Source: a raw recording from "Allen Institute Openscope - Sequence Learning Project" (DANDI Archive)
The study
Head-fixed mice on a running wheel passively watch three 2 s greyscale natural movie clips (A, B, C) while two-photon microscopy images four visual cortical areas at two depths each. Random-order sessions come before and after training on the fixed sequence A-B-C. The study asks whether cortical neurons come to predict a learned sequence, and whether this is common to several areas.

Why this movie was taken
It is one of many recordings, not chosen for its content, from a random-order session with three earlier training sessions on record. Awake male mouse, 148 days, Cux2-CreERT2;Camk2a-tTA;Ai93(TITL-GCaMP6f); posteromedial visual cortex (PM), 169 µm deep, 31 min into the session. GCaMP6f in upper-layer excitatory neurons brightens when a cell fires. Left: fluorescence, fixed contrast. Right: same field as dF/F against each pixel's median in this clip, black 0% to white +36%; flickering speckle is noise. Pixels 1.21 µm; 142 frames over 59.32 s (about 0.42 s apart), each averaging 4 raw frames, smoothed, motion-corrected by the authors. Onsets (s): B -1.2, C 0.8, C 2.8, A 4.8, grey 6.8, A 8.8, A 10.8, C 12.8, grey 14.8, B 16.9, A 18.9, C 20.9, A 22.9, B 24.9, C 26.9, C 28.9, grey 30.9, C 32.9, C 34.9, A 36.9, grey 38.9, grey 40.9, C 42.9, B 44.9, C 46.9, B 48.9, grey 50.9, A 52.9, B 54.9, C 56.9, grey 58.9. Running: 37-64 cm/s (3 s means).

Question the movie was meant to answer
Which cells, if any, change in fluorescence, when, and is there any relation to the clips, grey screen or running?

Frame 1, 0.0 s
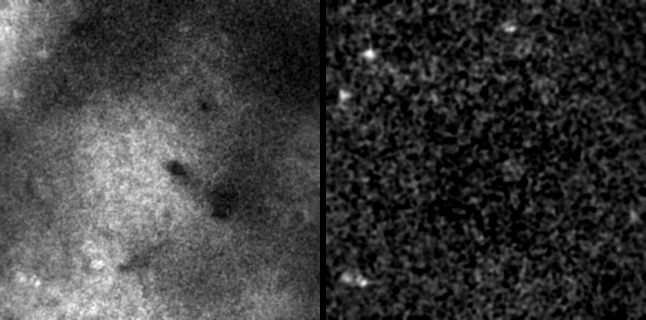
These are excitatory neurons in upper layer 2/3 of PM, a higher visual area that receives input from primary visual cortex. When one fires, calcium enters through voltage-gated channels and binds GCaMP6f. The sensor brightens quickly and fades over several hundred milliseconds, so in frames 0.42 s apart a brief burst should last only a frame or two, and single spikes may be missed. Firing here is typically sparse, and in mouse visual cortex running often raises responsiveness. This mouse runs throughout, so the movie has no resting state for comparison. Clips in random order, interleaved with grey, test whether particular cells follow particular images.

Most of the resting fluorescence is diffuse, probably from intermingled dendrites and axons, interrupted by dark gaps and broad shading that are probably blood vessels and their shadows. Clip B has been on for 1.2 s, and only a few compact sources, about the size of cell bodies, stand above their own medians: two neighbours near one edge, a close pair farther along that side, and a weaker one across the field. The rest stays within noise. A bright cell near the pair shows no matching rise, so its brightness is mostly steady baseline. One frame cannot tie these cells to clip B; they may be firing spontaneously or still decaying from earlier activity.

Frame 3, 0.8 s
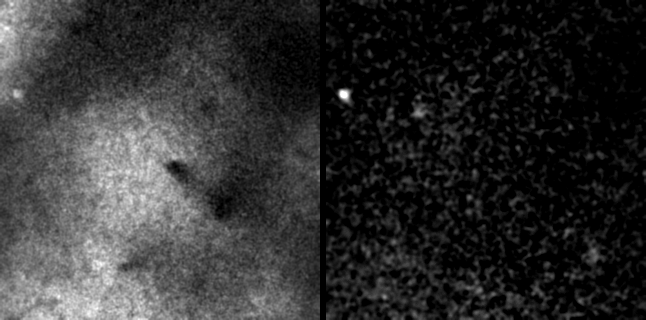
Firing narrows to one neuron as clip B gives way to C. The lower of the two neighbours near the edge, only modestly raised at first, roughly doubles by 0.4 s and stays strong at 0.8 s, when its cell body also stands out in raw fluorescence. With GCaMP6f's fast decay, holding that level probably took continued spiking rather than one brief burst, though dF/F is clipped at the display maximum, so its peak cannot be read. Its neighbour faded over the same two frames, and the close pair was already gone by 0.4 s, as expected when firing stops and calcium is cleared. Nearby cells are therefore not firing as a unit.

Two other cells mark late B. The weaker source in the dim upper region is still raised at 0.4 s, and a small cell at the lower margin switches on only then, 1.6 s into B; both are near baseline at 0.8 s. All these rises came before C began at 0.8 s, so C cannot have started them. Late B scenes or spontaneous activity could have, and later Bs can tell. Background dF/F also falls late in B, for a reason three frames cannot show.

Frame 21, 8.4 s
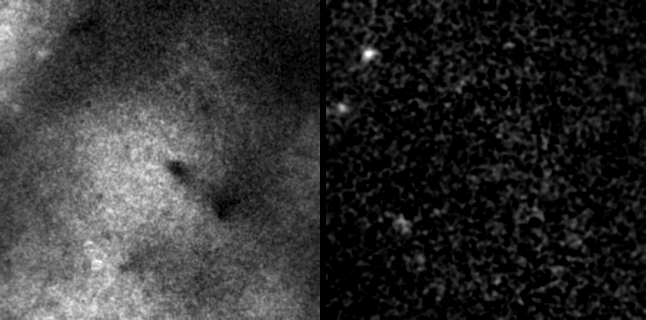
Two trials of clip C already repeat a pair of neurons at the same phase. In the first C, a lower-margin cell is strong at 2.1 s and a cell at the field's edge at 2.5 s, 1.3 and 1.7 s into the clip. In the second, the lower-margin cell is raised again at 4.2 s, 1.4 s in, and the edge cell peaks at 4.6 s, 1.8 s in. Both are quiet during A, so late-C scenes probably drive them. A tapered, pyramidal-looking cell is raised with them, strongly at 2.1 s and weakly in the repeat. A small cell near it leads, raised 0.9 s into the first C, back at baseline by 2.9 s and raised again at 3.4 s, so this is renewed firing. Two others are strong early in the second C only.

During A, at 5.9 s, a neuron beside the vessel-like gap and another beyond the gaps rise sharply. A lower-margin cell follows at 6.3 s, and one bordering the dim upper region at 6.7 s, so A also recruits cells in turn. Grey does not silence the field: an edge cell is raised from 7.2 to 8.4 s and another brightens, probably from spontaneous, running-related or delayed drive. Background dF/F falls late in both Cs and through most of A, and is higher in grey.

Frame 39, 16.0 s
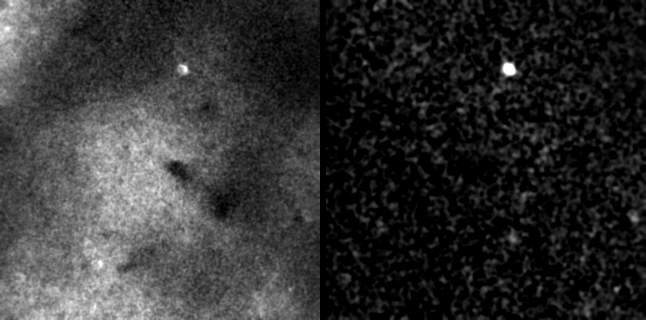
Clip A recruits the same neurons in the same order on three presentations, so A's scenes probably drive them. The site beyond the vessel-like gaps fires at 5.9, 9.7 and 11.8 s, each 0.9-1.1 s into A, and returns to baseline between, at 10.9 s. The cell beside a gap is raised in the same frames, more weakly in the last. A lower-margin cell follows, strong at 10.1-10.5 s and again at 12.2 s, 1.3-1.7 s into A as at 6.3 s. A cell bordering the dim upper region comes last, intense at 10.5 and 12.6 s, 1.7-1.8 s in, as at 6.7 s. Each clears before the next A, so this is renewed spiking rather than lingering calcium, and one grey-preceded A and one A-preceded A give the same order.

Clip C at 12.8 s again brings up its late group: the lower-margin cell, the tapered cell and the edge cell at 14.3 s. A weak source at 13.5 s, close to the A-responsive site, is probably a different, early-C cell. At 16.0 s, 1.2 s into grey, another neuron fires strongly; it was not raised at 14.7 s, so this is new firing rather than decay left over from C. Spontaneous or running-related drive is plausible.

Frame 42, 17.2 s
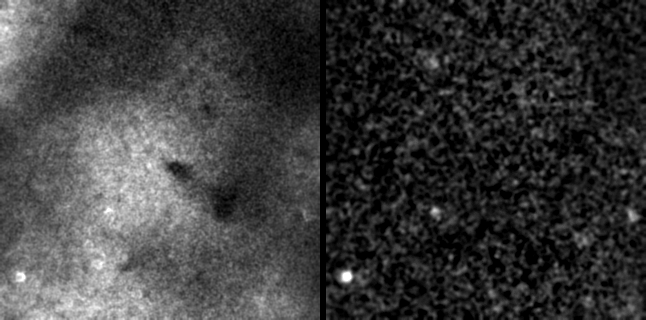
Firing passes through three widely separated neurons in about a second, and the first two handovers need no image. The cell firing at 16.0 s falls from the display ceiling to a faint residue by 16.4 s, so its burst had probably ended and calcium was being cleared. In that same step a second neuron, below and to one side of the vessel-like gap, rises from baseline to strong activity. It stays high at 16.8 s, probably from a burst of several spikes, and only a weak residue remains at 17.2 s. It began during grey, before B at 16.9 s, so B did not drive it; spontaneous, running-related or delayed post-clip activity remain possible.

A third neuron, near the lower margin, is quiet at 16.8 s and strong at 17.2 s, about 0.3 s into B. The same site was strong at 2.9 s and raised at 5.0 s, just after a repeated C and an A began. It may therefore respond around the change from one stimulus to the next rather than to B itself. Background dF/F jumps by about 5 percentage points at B's onset.

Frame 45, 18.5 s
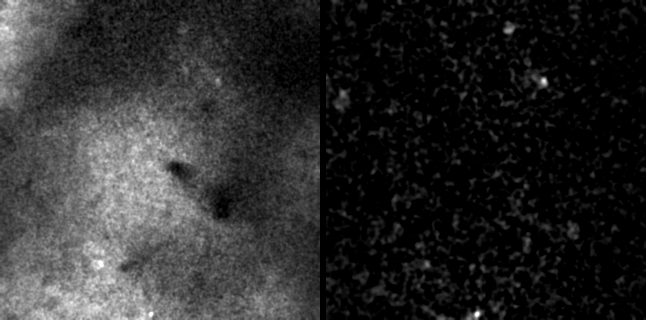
Clip B calls up scattered neurons in turn, and two of them match the earlier B. The cell that was strong 0.3 s into B is no longer raised at 17.7 s, so its burst was probably brief; a weaker source nearby at 17.7 s is a neighbour. A neuron in the dim upper region then rises, strong by 18.1 s and partly faded by 18.5 s, as expected when spiking stops and calcium is cleared. It was also raised at 0.0 s, like 18.1 s 1.2 s into B. At 18.5 s, 1.6 s into B, a lower-margin cell switches on at the site raised at 0.4 s, also 1.6 s into B. Two trials cannot settle it, but a B-driven order, upper-region cell first and lower-margin cell second, is now a good candidate. Another cell appears at 18.5 s deeper in the upper region, without a match so far.

Background dF/F drops across the field by 18.5 s while individual cells fire, as it did late in the earlier B. The diffuse signal therefore does not simply sum the active cell bodies.

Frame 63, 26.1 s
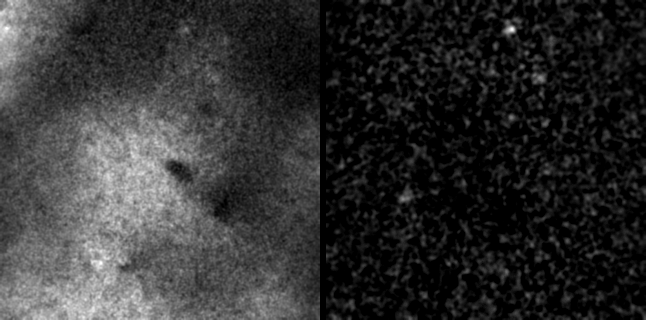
Clip A recruits its neurons again, and on its second pass here it ends in the widest burst so far. The site beyond the vessel-like gaps is intensely active at 19.8 s and again at 24.0 s, 0.9-1.1 s into each A, as in the three earlier As. Its neighbour is weakly raised at 19.8 s and strong at 23.6 s, 0.7 s in, so the two differ in timing within the clip rather than trading places. Both are quiet during C. From 24.0 to 24.8 s several cells in and bordering the dim upper region fire strongly, one after another, mostly without a match in earlier As; they may reflect extra spontaneous or state-related drive on top of the clip.

In the C between, the lower-margin cell is very strong at 22.3 s, 1.4 s in, with the tapered and edge cells, the late-C group of earlier trials. For B, the upper-region neuron is raised at 26.1 s, 1.2 s in, as at 0.0 and 18.1 s. It was at baseline as this B began; a source active at 24.8 s lies about 50 µm away and is another cell. The late-B lower-margin cell is quiet at 26.1 s, but that is earlier than its usual phase.

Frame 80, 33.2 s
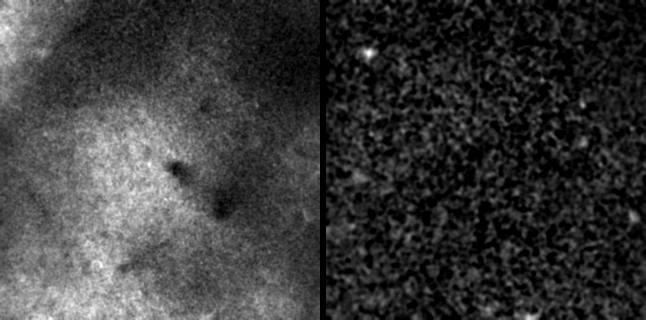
Clip C gives clear evidence of stimulus-locked firing, with different neurons at different points in the clip. The edge and lower-margin neurons are active at 28.2-28.6 s and, after falling quiet at 29.4 s, again at 30.3-30.7 s, 1.3-1.8 s into each C, as in every earlier C. The tapered cell and one in the dim upper region join them.

An earlier phase has its own cells. One near the A-responsive site is raised at 27.3-27.8, 29.4 and 33.2 s, 0.3-0.9 s into C. The small cell near the edge is weakly raised at 27.8 s, extremely strong at 29.4-29.9 s and weak at 33.2 s, so its phase repeats while its strength varies widely. A third, near the lower margin, is strong as the second C begins and again as grey begins at 31.1 s, so it follows the end of a C rather than a particular next image. Firing unrelated to C continues: one neuron is strong at 32.0 s in grey, and another, raised from 31.6 s, is still active at 33.2 s.

Background dF/F is again low late in both Cs and recovers at the next onset, so it follows phase within the clip.

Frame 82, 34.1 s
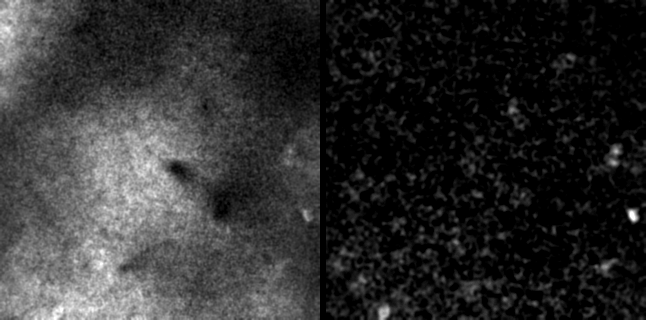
One edge neuron builds up activity through clip C while others turn over. Weakly raised 0.3 s into C, it is stronger at 33.7 s and reaches the display ceiling by 34.1 s, when its cell body also stands out in raw fluorescence. That stepwise climb suggests calcium from successive spikes adding up. It is the small cell raised 0.5-1.3 s into earlier Cs, most strongly at 29.4-29.9 s, and it lies on the opposite side from the edge cell that fires late in C. Its phase makes C a probable drive, although its strength varies several-fold between trials. The two other cells raised at 33.2 s, one near the edge in the upper part and one at the lower margin, are quiet by 33.7 s, as expected after brief bursts.

At 34.1 s, 1.2 s into C, a close pair near the edge and the late-C lower-margin cell brighten as background dF/F falls. The lower-margin cell rises here in every C, so clip-driven spiking explains it better than a focus shift. The fall itself is the usual one within C. The vessel-like gaps look darker mainly because a diffuse signal has been subtracted from gaps and tissue alike.

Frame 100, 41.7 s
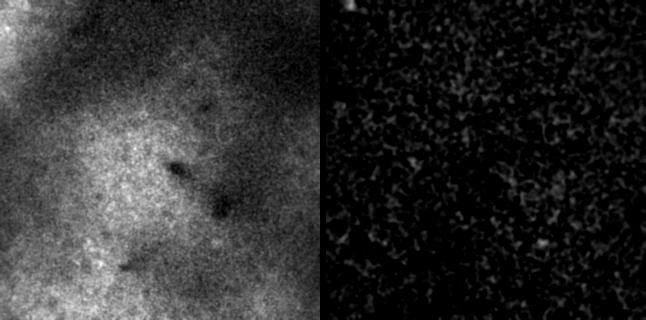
Neurons change with clip and phase over this interval, then fall nearly silent in grey. As the first C ends and the second begins, at 34.9-35.3 s, two neurons near one edge fire at the display ceiling. The lower of them fires again at 37.0 s as A begins, and was strong just after earlier Cs ended, so C's last scenes or the change out of C may drive it. Late in the second C the lower-margin and edge neurons fire together at 36.6 s, 1.7 s in, as in earlier Cs. The lower-margin cell had been raised in the C before and quiet at 35.3 s, so its calcium cleared and rose again.

During A the familiar order returns. At 37.9 s, 1.0 s in, the site beyond the vessel-like gaps and the cell beside a gap fire; a lower-margin cell peaks at 38.3 s; the cell bordering the dim upper region is strong at 38.7 s. By 39.1 s no cell stands out, and mainly one edge cell is weakly raised later in grey, although the mouse keeps running; running alone is therefore insufficient. Earlier grey periods did contain firing. Background dF/F again bottoms out late in C and is flat through grey, as expected if it follows the clips.

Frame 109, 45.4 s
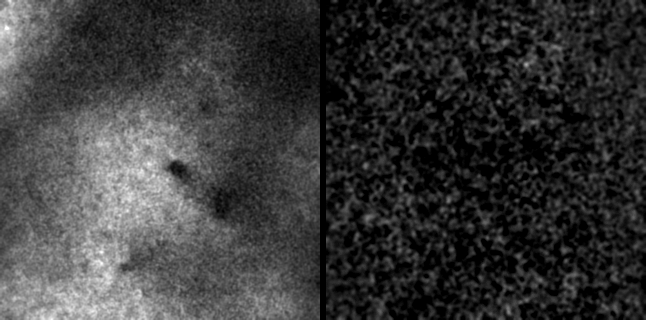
Clip C recruits its neurons once more as a short sequence. Two early-C cells, one beyond the vessel-like gaps and the small edge cell, are raised at 43.3 s, 0.4 s in. The lower-margin cell fires intensely at 44.2 s, 1.3 s into C, and has largely faded by 44.6 s, while the cell at the field's opposite edge climbs from weak to strong, 1.7 s into C. These are the cells active at the same phases in earlier Cs, and the opposite changes in that step argue against one shared focus shift causing both. This repeat after two grey periods suggests that C's own content drives them, whatever came before. A neuron beside the vessel-like gap was raised at 43.8 s, but is quiet by 44.2 s.

Firing without an image continues too: a cell at the upper edge strengthened at 42.1 s in grey and was quiet by 42.9 s. Background dF/F hits another low late in C and recovers by 45.4 s, 0.5 s into B, when no cell fires strongly. A low at this phase in C after C, with a flat level in grey, ties the diffuse signal to the clip rather than to chance movement.

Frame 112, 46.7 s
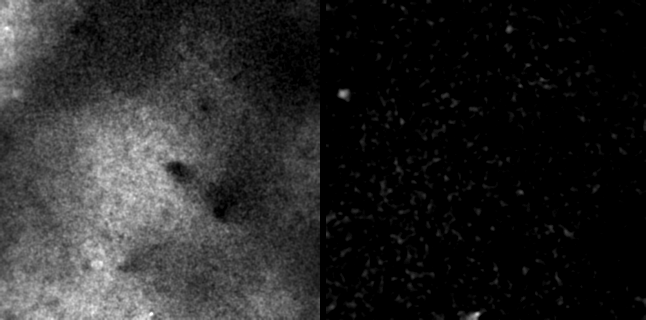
Clip B now has strong evidence for a locked response. A neuron in the dim upper region is at baseline 0.5 s into B, weakly raised at 45.9 s, strong at 46.3 s, when its cell body also shows in raw fluorescence, and down to a residue by 46.7 s. It is the cell raised about 1.2 s into all three earlier Bs and at no other time. It starts from quiet, so calcium carried over from before the clip is an unlikely explanation, and a particular B scene probably drives it.

As it fades, two others switch on 1.8 s into B, one at the lower margin and one near the opposite edge. The lower-margin cell sits at the site raised about 1.6 s into earlier Bs, at 0.4 and 18.5 s, so B appears to drive the two cells in order. The cell near the opposite edge was intense late in B at 0.4 s, but not in the other Bs, so its link to B is weaker.

Background dF/F collapses late in B, as at 18.5 s, so this low is not specific to C. A fall late in both clips points to something they share in time, not to one focus shift.

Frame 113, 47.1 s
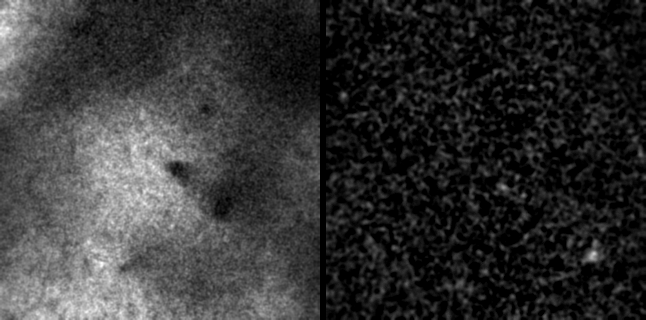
The active set turns over again at the B-to-C change. The neuron at the lower margin is no longer raised, and the one near the opposite edge is down to a trace, while a cell beyond the vessel-like gaps rises from noise to moderate activity. A fainter extension from its body may be a proximal dendrite. C began only about 0.2 s earlier, but the same site was moderately raised at 1.3 s and at 26.9-27.3 s, each within half a second of a C onset. It was quiet at most other C onsets, so it may respond to C's opening unreliably; late-B or spontaneous spiking remain possible.

Background dF/F has recovered within one frame, as at earlier clip changes. It rises by about the same amount inside the dark gaps as beside them. Such a uniform step fits distant out-of-focus fluorescence or stray light from the screen better than tissue movement, and the lower-margin cell's rise at 46.7 s, at its usual late-B phase, stands as probable spiking.

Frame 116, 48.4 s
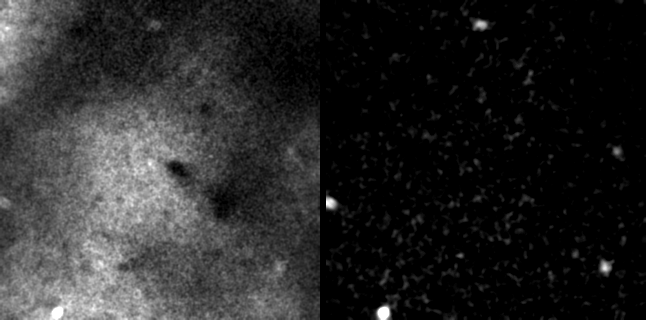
Clip C recruits a whole late-phase group, in the order seen in earlier Cs. The lower-margin cell is weakly raised at 48.0 s, 1.1 s into C, and at the display ceiling by 48.4 s, when its body is also very bright in raw fluorescence. The edge cell is at baseline at 48.0 s and strong by 48.4 s. Following B this time, the repeat strengthens the case that C's own scenes drive them.

Other members join. The tapered cell is active by 48.0 s and strengthens, as about 1.2-1.5 s into earlier Cs. A neuron in the dim upper region switches on at 48.4 s, as it did late in earlier Cs. Another, beyond the vessel-like gaps, peaks at 48.0 s and is fading as the pair strengthens; it was only weakly raised at this phase in some earlier Cs, so its drive is less reliable. The neuron raised at 47.1 s is back near noise by 47.5 s, so its activity was brief.

Background dF/F falls through C as before. These staggered, opposing changes in single cells are not what one shared focus shift would produce.

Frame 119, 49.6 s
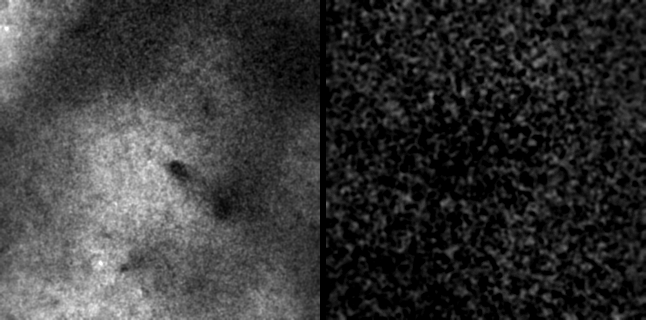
Neurons in PM hand over once more at the end of C, then fall nearly silent as B begins. By 48.8 s, 1.9 s into C, the lower-margin cell is well below its ceiling and its edge partner is weaker, as expected once spiking stops and calcium is cleared. The upper-region neuron, the tapered cell and the cell beyond the vessel-like gaps are already near noise, so their activity was brief. In that same frame two other neurons switch on near the edge cell's side, the lower one ring-shaped, as when GCaMP stays out of the nucleus. Both sites were also active around the end of earlier Cs, strongly at 2.9 and 34.9 s, so C's last scenes or the change out of C may drive them, with very variable strength.

Both linger at 49.2 s, 0.3 s into B, and by 49.6 s no cell stands out. Early B was similarly quiet at 45.4 s, also after C. Meanwhile diffuse dF/F recovers, as at earlier clip changes, while cell bodies are quiet; it therefore reports something other than local somatic firing.

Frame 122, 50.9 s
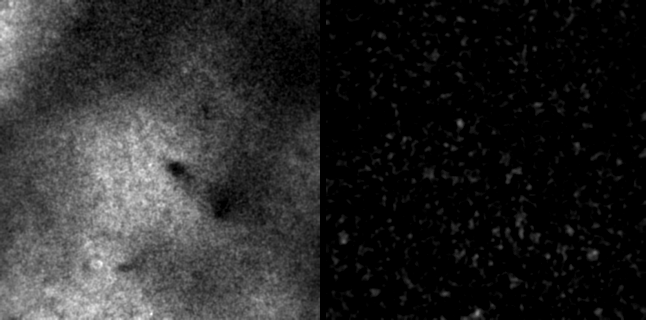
Clip B again recruits its candidate neurons, in the same order as in the previous B. The neuron in the dim upper region, near baseline at 49.6 s, is strong at 50.1 s, 1.2 s into B, alongside a weaker neighbour. Its match to all four earlier Bs, again from a quiet start, makes drive by a particular B scene very likely. Both are fading at 50.5 s as the lower-margin cell switches on, 1.6 s into B; it is the cell active late in B at 0.4, 18.5 and 46.7 s.

By 50.9 s the lower-margin cell has begun to fade and the field is otherwise quiet. The bright cell near the opposite edge at 46.7 s has no strong counterpart here, so that response is unreliable. Background dF/F falls late in B once more, beginning before grey, so grey did not start it. Because the lower-margin cell brightens while its surroundings dim, genuine spiking explains it.

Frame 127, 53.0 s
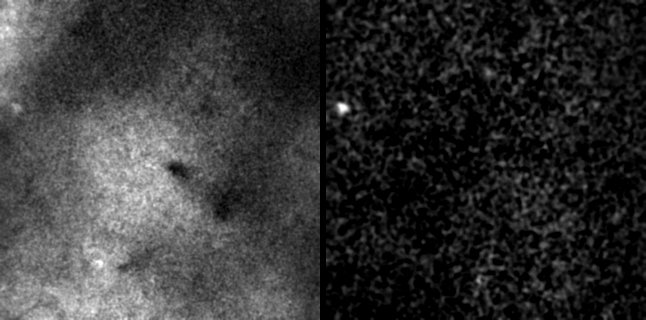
One neuron fires persistently through grey, without a clip to drive it. Close to the field's edge, it is at noise at 51.3 s, moderately raised by 51.7 s and strong at 52.2 s, with its body visible in raw fluorescence. It dips slightly at 52.6 s, then reaches its highest level at 53.0 s. GCaMP6f's fast decay makes repeated spiking likelier than one burst. A began only about 0.1 s before this frame, so it cannot have started the activity and probably did not cause the last increase. The same site was active through the grey at 7.2-8.4 s and more weakly at 40.4-41.2 s, but not at 15-17 s and barely at 31-33 s. It was also raised early in several As. Grey may therefore favour it without reliably driving it; running-related or delayed post-clip drive could contribute.

A second neuron, deeper in the field, peaks at 52.2 s, fades at 52.6 s and is at noise by 53.0 s. Its opposite course argues against one focus shift explaining both. Two weaker sources at 51.3 s were gone one frame later. Diffuse dF/F recovers from the late-B low during grey, so it needs no new clip.

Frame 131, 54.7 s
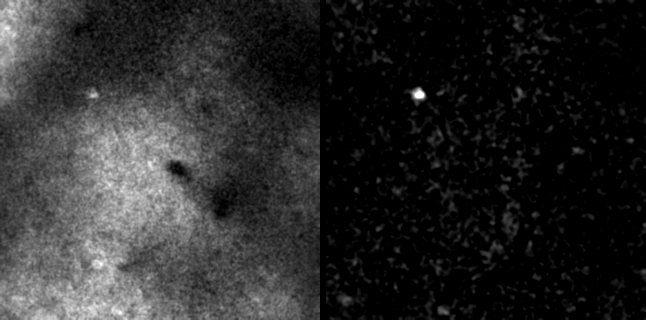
Clip A recruits a large set of cells in the order seen on every earlier presentation. The persistent edge cell fades by 53.4 s and is at noise by 53.9 s, so its burst outlasted grey only briefly. At 53.9 s, 1.0 s into A, the site beyond the vessel-like gaps reaches the display ceiling, the cell beside a gap fires strongly, and several weaker ones join. The first has fired at this phase in all six earlier As and the second in five, after grey, A and C alike, so A's scenes drive them.

A lower-margin cell peaks at 54.3 s, 1.4 s into A, its phase in earlier As. The gap-side cell is already quiet, so the two differ in timing. By 54.7 s a neuron bordering the dim upper region has climbed from weak to intense, 1.8 s into A. It did the same late in every earlier A, as at 12.6 and 38.7 s, so it closes A's sequence rather than firing by chance; B, still 0.2 s away, cannot have started it. Such a relay of cells lets this small population mark where in the clip the animal is.

Diffuse dF/F falls, rebounds and falls again within A, the same three-step course as in earlier As.

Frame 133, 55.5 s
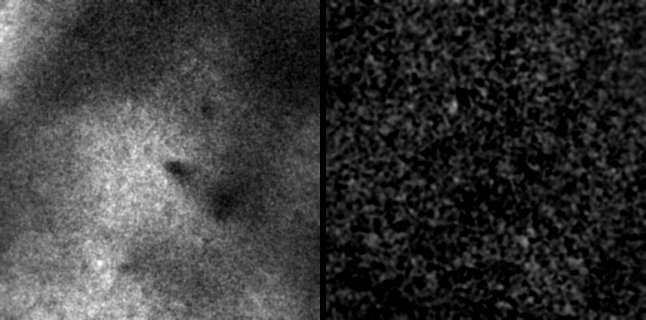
PM's upper-layer neurons fall quiet as A gives way to B. The neuron bordering the dim upper region drops from the display ceiling to a faint patch by 55.1 s, 0.2 s into B, and is at noise by 55.5 s, so its calcium cleared after a short burst tied to late A. The weak lower-margin sources fade with it.

By 55.5 s, 0.6 s into B, no cell stands out beyond a faint interior source barely above speckle. Early B was similarly quiet at 45.4 and 49.6 s, both after C. Finding it after A suggests that B's opening scenes drive few of these cells, whatever came before. The cell strong 0.3 s into B at 17.2 s is quiet here. It was moderately raised at 25.2 s and weakly at 49.2 s, but strongest just after Cs ended, so it is not a reliable B-onset responder.

Diffuse dF/F recovers across the field only at 55.5 s, without cell-body firing, as early in the two previous Bs. It therefore follows the clip rather than these cells. Its near-equal size over dark gaps and bright tissue suggests distant out-of-focus fluorescence or stray screen light more than tissue movement.

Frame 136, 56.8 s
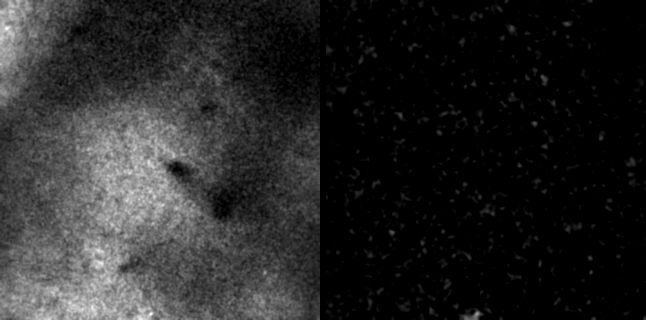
Clip B again recruits its candidate neurons in the same order, this time after A instead of C. The neuron in the dim upper region begins to rise by 56.0 s, 1.1 s into B, is strong by 56.4 s with its body visible in raw fluorescence, and is fading at 56.8 s. A second neuron deeper in that region appears only at 56.4 s, as it did at 18.5 s at a similar phase, so its burst was brief. As the upper-region cell peaks, a lower-margin cell begins to rise and it stays moderately active at 56.8 s, 1.9 s into B and just before C; it is the late-B cell seen earlier. The repeat after a different preceding clip suggests that B's scenes drive this short sequence, without needing a learned prediction.

Diffuse dF/F falls stepwise to another deep late-B low, as in earlier Bs. The lower-margin cell brightens against that fall, so its rise is its own spiking rather than part of the diffuse change.

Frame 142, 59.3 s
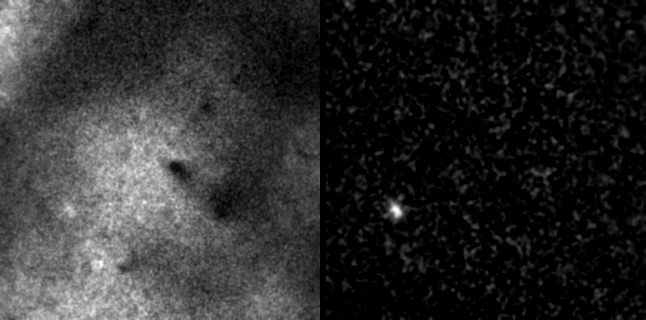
Clip C recruits its neurons once more, in the same order as before. Early in C, one neuron is briefly raised at 57.2 s, at a site also raised near several earlier C onsets. The early-C cell beyond the vessel-like gaps follows at 57.6 s. The tapered cell and another near the edge peak at 58.1 s, as about 1.2 s into earlier Cs, though the second responds less reliably. The lower-margin cell begins to rise in that frame. By 58.5 s it is intensely active and has been joined from baseline by its edge partner, and both are reduced by 58.9 s. This is the eleventh C, and the late pair has fired in every one, after A, B, C and grey.

A neuron inside the field, faint at 58.1 s, is raised at 58.9 s and strongest at 59.3 s. Its rise began too close to grey onset for grey to have started it, so late-C or spontaneous drive is likelier.

Over the movie, small groups of neurons fire in order at particular phases of A, B and C, alongside firing with no evident clip relation. Diffuse dF/F also follows clip phase. Continuous running leaves its effect on the cells untested.

